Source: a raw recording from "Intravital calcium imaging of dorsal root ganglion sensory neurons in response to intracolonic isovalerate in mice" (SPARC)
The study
The authors image the exposed L6 dorsal root ganglion of live NaV1.8-GCaMP6s mice under isoflurane, with the spine stabilised, to ask whether isovalerate (200 µM), delivered into the colon through a rectal catheter, affects sensory neuron activity, and whether serotonergic signalling is involved. A separate group gets alosetron, a 5-HT3 receptor antagonist, 10 minutes before isovalerate. Males and females are used.

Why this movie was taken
It is one of many recordings, made at baseline and after the enema, to compare activity across treatments and sexes. This mouse is in the isovalerate enema group, without alosetron. The file's protocol step and any enema time are not recorded, so it may be baseline, treatment or both. Grey is GCaMP6s in NaV1.8 neurons, brighter when calcium rises. Single panel, 512 by 512 pixels, 1.66 µm per pixel; 432 frames over about 438 s, about 1 per second. Lightly smoothed, gamma 0.7, one contrast for the whole movie; movement is not corrected, so tissue shifts or focus changes can alter brightness. It was not chosen for its content and may be uneventful.

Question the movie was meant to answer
Does calcium in individual ganglion neurons change during the recording, and if so in which cells, when and for how long?

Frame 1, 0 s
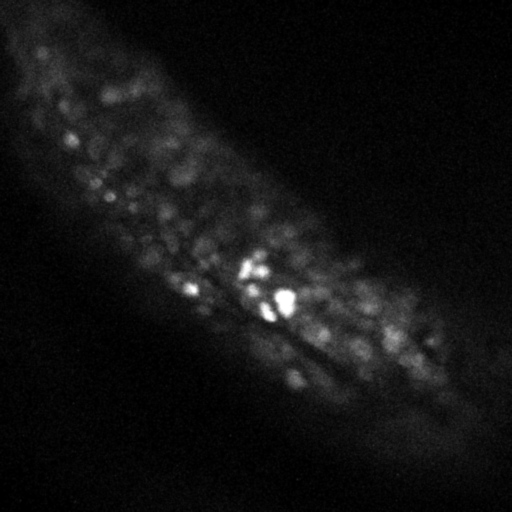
The L6 dorsal root ganglion holds the cell bodies of sensory neurons whose single axon splits, one branch running to the periphery and the other to the spinal cord. NaV1.8 marks mostly nociceptors and other small to medium neurons, in keeping with the rounded somata, many about 20 to 35 µm across, packed along this elongated ganglion. Only a minority are likely to serve the colon. In other work, isovalerate makes enterochromaffin cells release serotonin, which excites nearby mucosal endings through 5-HT3 receptors. Spikes travelling up the axon can invade the soma and open voltage-gated calcium channels, so GCaMP6s brightens within about a second and fades over seconds. Sensory somata have almost no synapses on one another, so each should mostly report its own input.

Most neurons now sit at low, even fluorescence, as expected of quiet cells with little free calcium. A cluster in the middle of the ganglion, beside a dark cleft that is probably a vessel or fibre tract, is far brighter, with one saturated body that may be two touching cells. These neurons could be firing, express more indicator, or hold high calcium after surgical injury; one frame cannot separate these. A fall in their signal would favour activity, while steady brightness would favour expression or damage.

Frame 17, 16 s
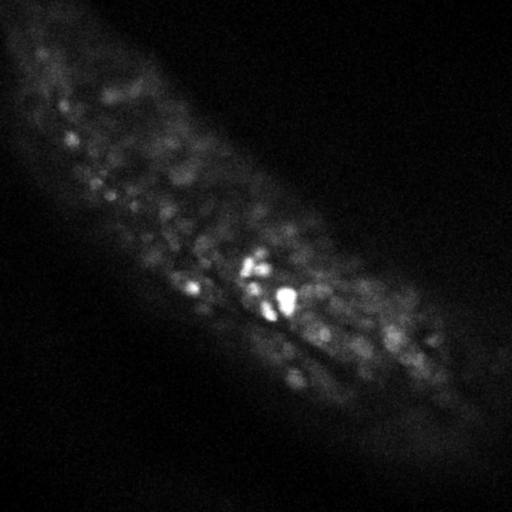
At least three neurons are already clearing calcium as the recording opens, so the ganglion is not silent. A soma about 135 µm from the saturated body, toward the far end and the edge away from the cleft, glows at more than twice its resting level in the first 3 s and falls smoothly to rest by about 10 s. A close neighbour falls from about twice its rest over the same seconds, and a soma a similar distance away on the other side of the bright group falls from about 1.7 times. Pumps and exchangers clearing calcium after spike trains that began before or with the first scans would give these decays. The tissue beside the cleft slides about 3 µm in this time, but the far end moves about 1 µm, so movement explains the falls poorly.

The bright central group stays far brighter than the rest, although several of its members lose roughly 5 to 10% of their signal. A brief burst would have faded by now, so high indicator content or chronically raised calcium remains more likely; in the saturated body changes would be hidden. As the enema time is unknown, these early responses cannot show whether isovalerate is present.

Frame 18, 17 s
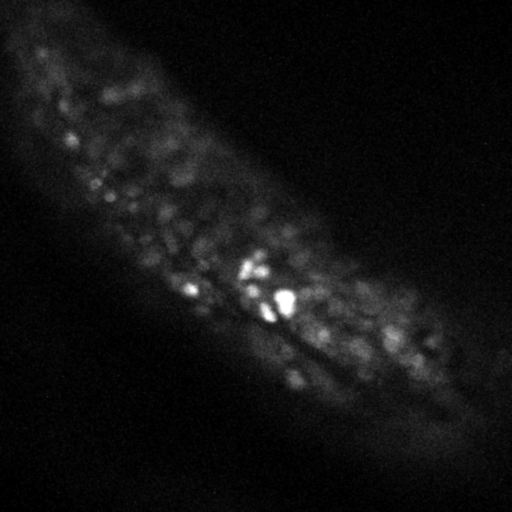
One neuron may fire in this second: a dim soma past the far end of the ganglion, about 330 µm from the saturated body, roughly doubles its signal between the two scans, a jump fast enough for spikes opening calcium channels. A slow fade over the next few seconds would support that. Elsewhere no neuron clearly rises, and the three somata that were clearing calcium earlier are at or near rest.

The ganglion also moves: the bright central cells shift together by about 3.5 µm, while tissue beyond the cleft moves under 1 µm. Breathing or pulse probably causes this, either by bending the tissue or by moving it partway through the roughly one-second scan.

One small soma along the ganglion's edge changes from a filled spot to a ring with a dim centre. GCaMP6s is usually kept out of the nucleus, so the focal plane has probably moved to cut through this cell's nucleus. A calcium rise should brighten the cytoplasm rather than hollow out the cell.

The slight dimming in some of the bright upper cluster comes with the same shift, so it is not convincing evidence of falling calcium.

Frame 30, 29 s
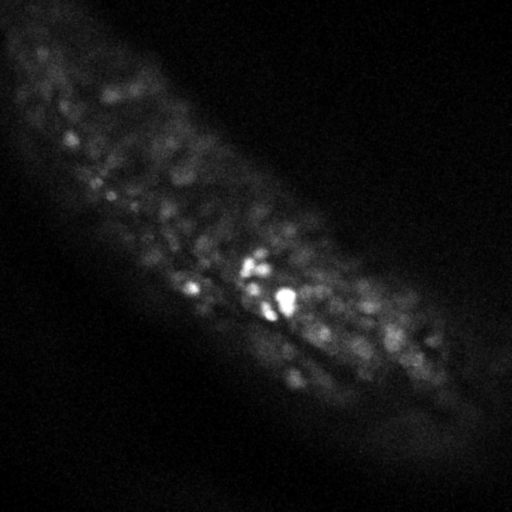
The neuron about 135 µm from the saturated body, toward the far end and away from the cleft, fires again. It is the cell that was clearing calcium in the first 10 s. From rest it climbs in steps from 22 s to about 2.6 times its resting level at 27 s and is still high at 29 s, while nearby somata change much less. Stepwise build-up suits several spike bursts in close succession, since GCaMP6s sums closely spaced spikes. The tissue shifts slightly here, but a second rise of the same form in the same soma makes focus an unlikely cause.

Other neurons respond briefly and separately: a soma about 60 µm from the saturated body and another about 130 µm away both roughly double at 19 to 20 s, one about 470 µm away near the end with the small ring-shaped somata does so at 23 s, and one about 135 µm away toward that end brightens at 24 s. The dim soma past the far end fades over the few seconds after its jump at 17 s, which supports firing. Each cell keeps its own timing, as expected when each reports its own axon.

The central neurons keep most of their signal. Nothing here singles out isovalerate as the cause.

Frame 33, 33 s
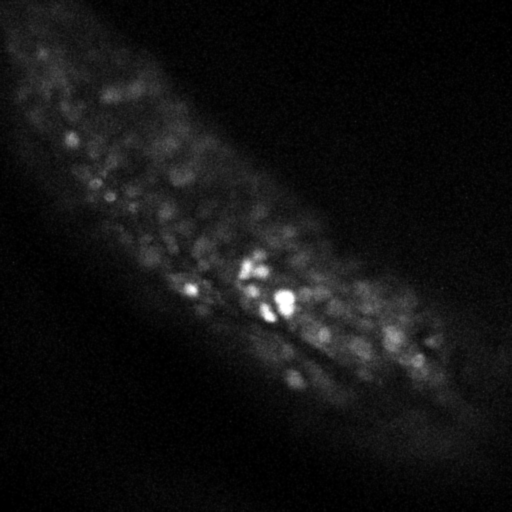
The neuron about 135 µm from the saturated body lowers its calcium: its signal falls from about 2.4 times rest at 29 s to 1.5 times at 33 s. It has now been raised for about 11 s, fitting repeated bursts followed by clearance through pumps and exchangers and slow GCaMP6s decay. The central cells shift by about 3 µm in these seconds, but the tissue near this neuron moves only about 1 µm, and it made a similar fall in the first 10 s, so loss of focus is unlikely. Small edge somata show dim centres, so the focal plane has probably shifted there.

At the far end beyond this neuron, a compact soma about 240 µm from the saturated body brightens by more than a third within one scan at 33 s. It made a similar abrupt rise at about 11 s and faded within 3 s, so a second short spike train is probable.

The saturated body has a notched, two-lobed outline, supporting two touching neurons. The central group stays far brighter than its neighbours, which still favours high indicator content or chronically raised calcium.

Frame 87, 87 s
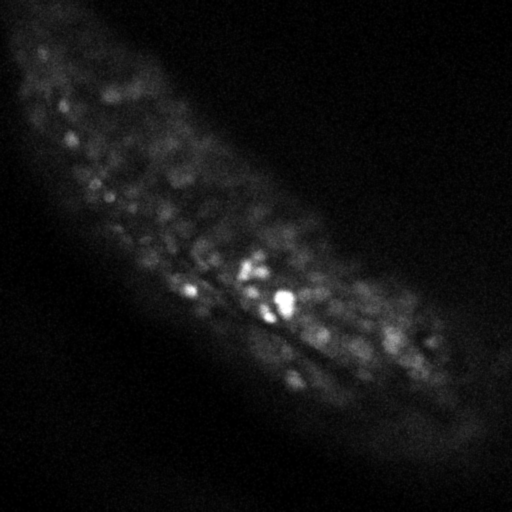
Scattered neurons fire on their own schedules over these 54 s, with no sign of many being recruited together. The soma about 135 µm from the saturated body toward the far end rises again near 56, 70 and 83 s. A soma at a similar distance on the opposite side builds to about 2.5 times rest between 47 and 54 s, a sustained burst, and fires briefly again at 75 s. The dim soma past the far end rises at 51 and 79 s, having also risen at 17 s, so its spacing is close to 30 s. Such repetition under anaesthesia suggests either intrinsic spontaneous firing or a rhythmic peripheral input. The compact far-end soma returns to rest by about 37 s and fires again at 55 to 59 s.

Near the end with the ring-shaped somata, a small soma about 490 µm away brightens at about 36 s and then stays high with rapid dips and rises to 87 s. Its swings follow neither the tissue movement nor its neighbour, so repeated firing holding calcium up is more likely than a change of focus.

The central neurons remain far brighter than the rest, but not unchanged: the upper of two lobes beside the saturated body has lost nearly 30% of its signal.

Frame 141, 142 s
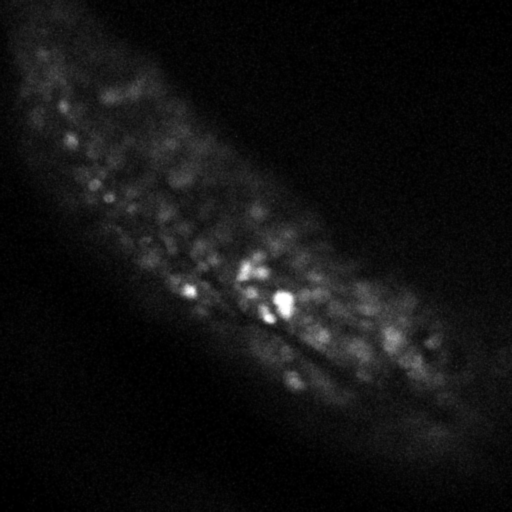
A strong, brief calcium rise breaks the background. A soma about 210 µm from the saturated body, toward the end with the ring-shaped somata, goes from barely visible to about 4.5 times its resting level at 93 to 94 s and has almost faded by 98 s. A sharp onset and decay over seconds suit a short high-frequency spike train. Several other neurons fire between 87 and 98 s, including one about 270 µm away on the same side (90 and 95 s) and one about 470 µm away (97 s). This loose grouping may reflect a shared input, but independent firing could give as many coincidences.

A different soma, about 170 µm from the saturated body toward the edge away from the cleft, is roughly doubled from about 92 to 97 s and again raised from about 139 to 142 s, plateaus that need continued firing. The soma about 135 µm away toward the far end fires at about 105, 125 and 141 s, and the dim soma past the far end at 113 and 142 s, still about 30 s apart.

The central neurons stay bright, apart from a continued slow fall in some. Few of these neurons are likely to serve the colon, and without an enema time none of this can be assigned to isovalerate.

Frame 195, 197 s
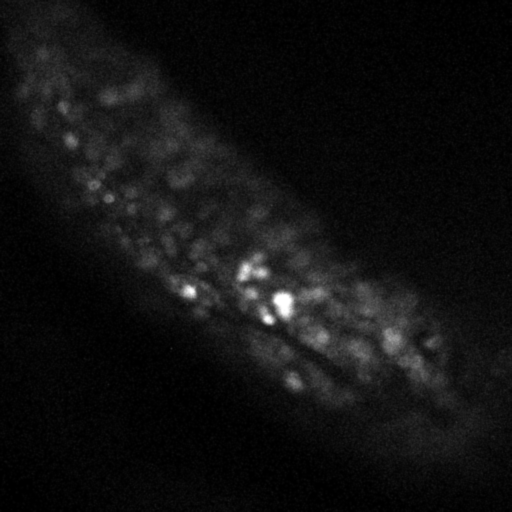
Activity returns to scattered single neurons, several of them firing repeatedly. The soma about 170 µm from the saturated body drops to rest by about 151 s, ending a plateau, and shows no comparable rise to 197 s; a fall over several seconds suits calcium clearance once firing stops.

A small soma roughly 65 µm from the saturated body on the side away from the cleft fires at about 180 s and more strongly at 187 to 188 s, reaching twice its resting level and decaying by 193 s. It has shown smaller rises of this kind since the start, at irregular gaps of roughly 15 to 45 s, so it is a repeatedly active neuron rather than a soma drifting through focus. The soma about 135 µm away toward the far end fires near 173 s, and the dim soma past the far end also fires at about 173 s, keeping its spacing of about 30 s. Beyond the cleft, a soma about 190 µm away rises by more than half at about 191 s and is still raised at 197 s, a plateau that would need continued firing.

The small edge soma again shows a dim nucleus at 197 s, a focus effect. The central neurons remain bright, and activity stays confined to separate cells.

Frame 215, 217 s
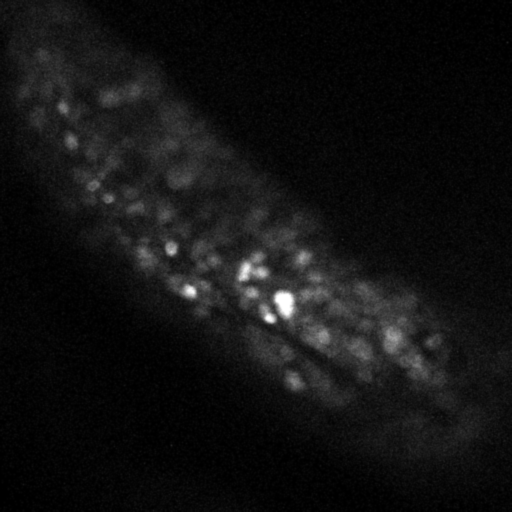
A population of neurons is now recruited together, unlike the scattered firing before. Within about 10 s from 204 s, roughly a dozen somata rise, most of them in the half of the ganglion with the small ring-shaped cells. The strongest four lie within about 90 µm of one another: the soma about 210 µm from the saturated body reaches seven times its resting level at 207 s, and its neighbours peak at four to six times between 206 and 209 s. Others follow about 370 and 470 µm away at 209 to 211 s and about 145 µm away at 213 s. The onsets are staggered over seconds and each soma decays at its own rate, while the ganglion moves less than half a micrometre per scan during the main rise. Spiking in many axons therefore explains this far better than focus.

The 210 µm soma is near rest by 214 s and fires a second, weaker train at 217 s; a neighbour about 250 µm away is still raised from its first when it rises again.

A shared event, such as contraction or stretch of a pelvic organ, touch or body movement, could drive many afferents at once. Excitation spreading between nearby somata through satellite glia or a vascular event could also contribute. The enema itself is another possible trigger, but its time is not recorded.

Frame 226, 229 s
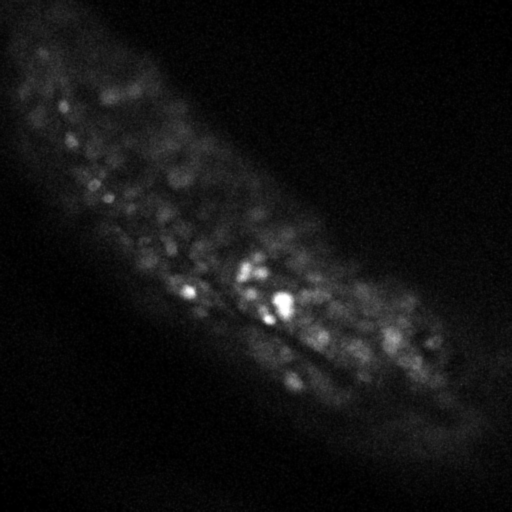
The recruited population gives way to its last responders and then quietens. The soma about 80 µm from the saturated body, away from the cleft, is high from about 217 to 224 s at up to 2.7 times rest, then clears to near rest by 229 s; a plateau this long needs repeated spiking. A soma about 370 µm away, toward the end with the ring-shaped cells, leaps to more than three times rest at 220 to 221 s and is nearly back by 225 s. Smaller rises appear at 221 to 222 s in somata about 130 and 300 µm away.

The soma about 210 µm away fires in distinct bursts, at 217, 222 and 225 to 226 s, each reaching three to four times rest and falling steeply within one to three seconds. Such falls suit GCaMP6s, whose half-decay in other neurons is roughly 0.4 to 1.8 s (PMC4177405), and its neighbour about 250 µm away decays smoothly from its own second rise over the same seconds. Repetitive bursting is therefore more likely than movement.

By 229 s nearly all the recruited cells are at or near rest, so the collective response lasted about 25 s. Differing durations suggest that the neurons may share a trigger but not the same spike pattern.

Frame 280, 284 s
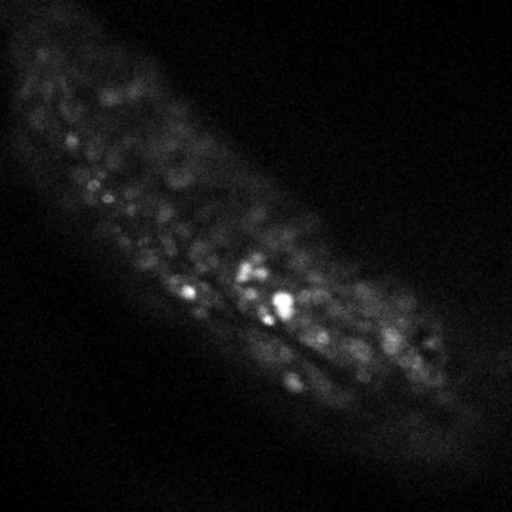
The ganglion falls back to sparse, separate firing after the collective episode, and no second group forms in these 55 s. The soma about 80 µm from the saturated body stays near rest, so its activity was a single episode. The repeatedly firing cells continue: the dim soma past the far end rises at 231 and 265 s, about 34 s apart, the soma about 135 µm away toward the far end at 252 and 279 s, and the one about 135 µm away on the opposite side at 231, 255 and 280 s. A soma about 270 µm away, one of those recruited at 206 s, fires again at 239, 243 and 269 s. The different intervals in these cells point to independent input or independent spontaneous firing.

The small soma roughly 490 µm away near the ring-shaped cells, bright with constant fluctuations before this, falls in steps to about half its 229 s signal by 242 s, recovers briefly at about 264 s and falls again. Its neighbour shows no such sudden drop, so this cell has probably ended a long period of nearly continuous firing, although focus may contribute.

The central neurons remain bright, some slowly losing signal, which does not separate focus drift or bleaching from falling calcium.

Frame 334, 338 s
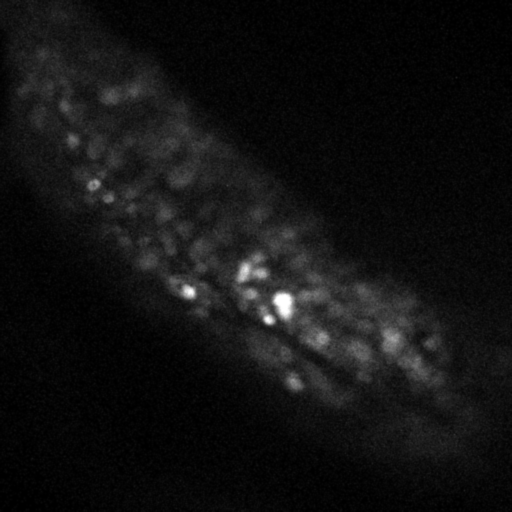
Several neurons fire clear, separate transients in this interval. One borders the cleft about 100 µm from the saturated body: it rises within a second or two at about 292 s, peaks near 2.5 times rest at 295 s and is back at rest by 302 s. The sharp onset and smooth decay, while the bright neurons nearby keep their shape, fit a spike train cleared within seconds.

A small ring-shaped soma at the edge, about 370 µm away, begins a run of transients, at about 301, 309, 324 and 333 s, growing from 1.7 to about 2.6 times rest. It is still raised at 338 s as a brighter ring. Its close neighbour stays nearly flat, so this is calcium rather than focus, and the larger last peak suggests more spikes in that burst.

The small soma about 490 µm away is active again at about 288 to 302 s, then weak, then intermittent, consistent with bursts of firing. The dim soma past the far end rises at 296 and 332 s, keeping roughly its usual spacing.

The central neurons still hold most of their signal, and no grouped recruitment like that at 204 to 229 s appears.

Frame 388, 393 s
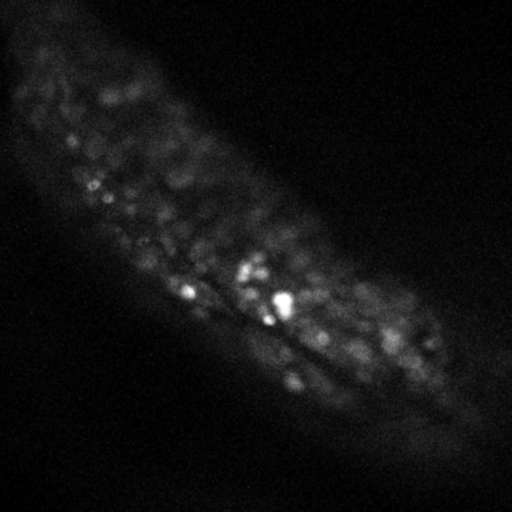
Single neurons keep firing separately. The strongest is a previously little-active soma about 270 µm from the saturated body, in the half with the ring-shaped cells, which jumps to about 2.7 times rest at 362 s and decays in a few seconds. A soma about 83 µm away, away from the cleft, doubles at 372 s, and two somata about 300 and 470 µm away fire within about 2 s of each other at 385 to 387 s.

A dim neuron lying among the bright central cells, about 50 µm from the saturated body, fires at about 347, 368 and 389 s. It shows that this cluster still contains neurons able to spike and clear calcium, whatever keeps its brightest members bright.

The small soma about 65 µm away on the side away from the cleft fires at about 376 and 382 s and is at rest by 393 s, continuing the repeated firing it has shown throughout. The dim soma past the far end rises once at 367 s, about 35 s after its last rise.

The focal plane also moves: a small soma about 250 µm away becomes a ring with a dim centre by 393 s, and an elongated bright body now resolves into two lobes. No collective recruitment appears.

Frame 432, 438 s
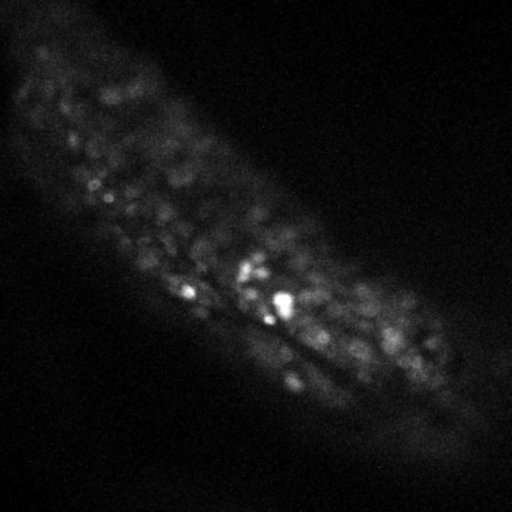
The small ring-shaped soma at the ganglion edge, about 370 µm from the saturated body, fires its largest burst of the recording. It is at rest by 400 s, rises after about 405 s to more than three times its resting level at 410 s, has fallen to 1.3 times by 416 s and is near rest from 420 s. The neighbour about 35 µm away stays flat, so focus explains this poorly; a spike train stronger than its earlier ones, followed by calcium clearance, fits.

Other neurons fire separately. A soma about 250 µm away, one of those strongly recruited at 208 s, rises to nearly three times rest at 396 s and has a smaller rise near 433 s. The dim neuron among the central cells peaks at about 411 s. The dim soma past the far end rises at 402 s, its thirteenth transient, and these have come every 32 s on average with little variation. Such regularity suggests a pacemaker in the cell or a rhythmic organ or muscle driving its ending.

The central neurons remain far brighter than the rest to the end, but several have lost about 20 to 60% of their initial signal. Without an enema time none of this firing can be tied to isovalerate.

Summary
NaV1.8 sensory neurons carry signals from peripheral endings to the spinal cord. Spikes invading their somata open calcium channels, and GCaMP6s brightens until calcium is cleared. This ganglion was active throughout its 438 s. Most somata stayed at rest, but about 50 of some 230 sampled gave at least one transient above half their resting level, mostly with fast onset and decay over seconds. Several fired repeatedly: a soma about 135 µm from the saturated body toward the far end about every 19 s, and one past the far end about every 32 s. The main event was a collective episode at about 204 to 229 s, when more than a dozen neurons were recruited, several rising four- to sevenfold. Tissue movement turned small somata into rings and altered faint cells, but it does not match these transients. A central group stayed far brighter than its neighbours, favouring high indicator content or chronically raised calcium. Several of its members slowly lost signal.

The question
Yes. Calcium changes in many individual neurons, mostly for about 3 to 12 s. The clearest are the soma about 210 µm from the saturated body (4.5 times rest at 93 s, seven times at 207 s, then bursts to 226 s), its recruited neighbours, the soma about 80 µm away (217 to 224 s), one about 370 µm away (220 to 224 s), one beside the cleft (295 s) and the edge ring (301 to 340 s and 410 s). About 20 cells were active within 20 s during the episode; shuffling each cell's timing gave at most 16. An earlier grouping at 87 to 107 s was not beyond chance. Grouped firing also occurs in a second recording of this ganglion and in one from a mouse in the alosetron group, so it does not by itself indicate isovalerate acting through 5-HT3 receptors. Other work reports isovalerate responses in 6.5% of male neurons, with activation reduced by alosetron (PMC13257258), but without an enema time nothing here can be assigned to it. The saturated body could hide changes.

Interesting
1. The collective episode has staggered onsets, and its four strongest members lie within about 90 µm. Elsewhere, clustered firing of adjacent DRG neurons was linked to small vessel movements in nerve-injured ganglia and was not seen to arise spontaneously in uninjured ones (PMC12140901). Here the cause could instead be one peripheral event, such as contraction of a pelvic organ, or surgical injury. The recruitment is well supported, its cause is not. Recording colon and bladder pressure and vessel diameter, with local nerve block, would separate these.

2. The dim soma past the far end fires 13 times at 32 ± 3 s, and a soma at the same place in the second recording fires at about the same interval. A cell pacemaker or a slow rhythm in a pelvic organ or muscle could set this; L6 also receives bladder afferents (PMC10392082, rat). High confidence in the rhythm, low in its source. Nerve block would stop it only if it is driven from the periphery.

3. Beside the saturated body, the upper of two lobes loses over 60% of its signal by 438 s, the lower under 20%, while a few somata elsewhere brighten by 8 to 18%. Uniform bleaching alone cannot do this; focus drift fits well, and falling calcium in one neuron is possible. Repeated z-stacks with a calcium-insensitive label would decide.

